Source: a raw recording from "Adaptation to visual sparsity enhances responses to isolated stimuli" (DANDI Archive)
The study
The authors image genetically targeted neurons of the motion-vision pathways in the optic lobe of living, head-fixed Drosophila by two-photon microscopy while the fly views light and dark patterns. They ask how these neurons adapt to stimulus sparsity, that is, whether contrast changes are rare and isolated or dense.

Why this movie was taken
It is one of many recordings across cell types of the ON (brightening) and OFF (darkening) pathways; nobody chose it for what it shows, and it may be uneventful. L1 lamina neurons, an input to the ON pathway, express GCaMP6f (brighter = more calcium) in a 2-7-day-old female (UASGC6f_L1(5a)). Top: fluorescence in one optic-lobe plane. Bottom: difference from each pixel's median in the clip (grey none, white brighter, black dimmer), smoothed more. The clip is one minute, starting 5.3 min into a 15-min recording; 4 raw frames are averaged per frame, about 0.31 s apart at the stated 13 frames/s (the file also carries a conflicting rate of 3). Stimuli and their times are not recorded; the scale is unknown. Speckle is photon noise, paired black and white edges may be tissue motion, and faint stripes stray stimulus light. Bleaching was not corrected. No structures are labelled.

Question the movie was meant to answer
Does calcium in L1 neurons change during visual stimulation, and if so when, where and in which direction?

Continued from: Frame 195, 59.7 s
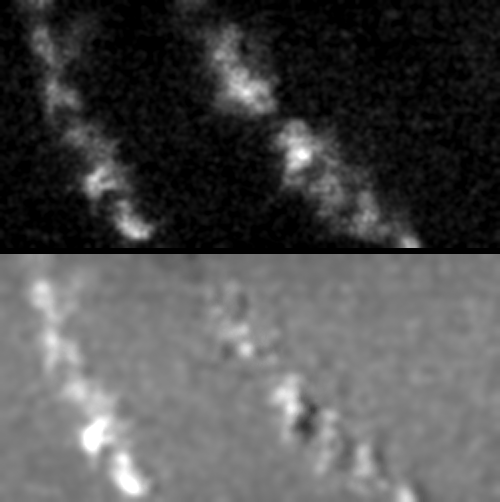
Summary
L1 neurons carry photoreceptor signals into the medulla. From other work, light releases histamine that hyperpolarizes L1; darkening lifts this inhibition, letting calcium enter the terminals. L1 then inhibits ON-pathway targets through glutamate (PMC6845231).

Two rows of L1 arbors, probably in layers M1 and M5, hold resting GCaMP6f signal throughout. For the first 9.5 s the dimmer row is mostly about 25% below its clip median, with one brief rise at 4.6 s. Its terminals then brighten together repeatedly, often for a single averaged frame: at 10.2, 11.7, 17.8, 18.8, 20.6, 25.8, 27.4, 30.5, 31.7, 32.3, 34.2, 35.7, 36.3, 37.8, 39.4 and 40.0 s. Both rows are low from 40.3 to 42.2 s. Longer rises follow at 42.5-43.4 and 45.2-46.8 s, then frequent ones to the end, strongest at 51.7, 54.2, 55.7 and 59.7 s, with short gaps such as 53.5 and 56.3 s. The brighter row changes in step but only about 15% as much, relative to its median. The rises are probably calcium; sideways brain movement is present throughout but does not track them.

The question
The movie answers this partly. L1 calcium probably does change: it rises together across columns, mainly in the dimmer row, clearest at 17.8, 25.8, 45.2-46.2 and 59.7 s, by 50-70% of the median. Sideways position does not predict the signal, and the arbors keep nearly the same pattern when bright and when dim. The abrupt 0.3 s falls are not evidence against calcium: in two other L1 flies, the corresponding row rises at the same moments of the recording and sometimes falls to baseline within one averaged frame, which shared stimulation explains and independent movement does not. Movement in depth may still add to some changes here. The low period at 40.3-42.2 s is shared by both rows, but could be light-driven inhibition or rest between rises. In those other flies L1 rises largely coincide with those of the OFF cell Tm1 in another fly, which suggests darkening, but without stimulus times this movie cannot show what triggered its own changes.

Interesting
1. The dimmer row gains several times more signal than the brighter row, despite its lower resting level (25.8, 46.2 s). Two other L1 flies show the same asymmetry, so chance focus is an unlikely cause. Calcium entry or clearance may differ between arbors of the same L1 cells, or the brighter row may contain more unresponsive fluorescence. I am confident in the difference, not in its cause. Sparse L1 labelling with a calcium-insensitive red marker, imaging both layers, would test it.

2. Terminals of neighbouring columns rise almost together, within one averaged frame. A full-field stimulus or shared circuit input could synchronize them. I am confident in the synchrony, less in its cause. Local flashes and darkness, with recorded stimulus times and fly movement, would separate these.

3. Rises become more frequent after about 30 s: frames more than 20% above the median number 7 in the first 30 s and 34 in the second. Bleaching would do the opposite. Denser contrast changes, the fly's behavioural state or a slow focus shift could be responsible; one minute makes this tentative. Alternating sparse and dense stimuli while tracking behaviour and depth would test it.

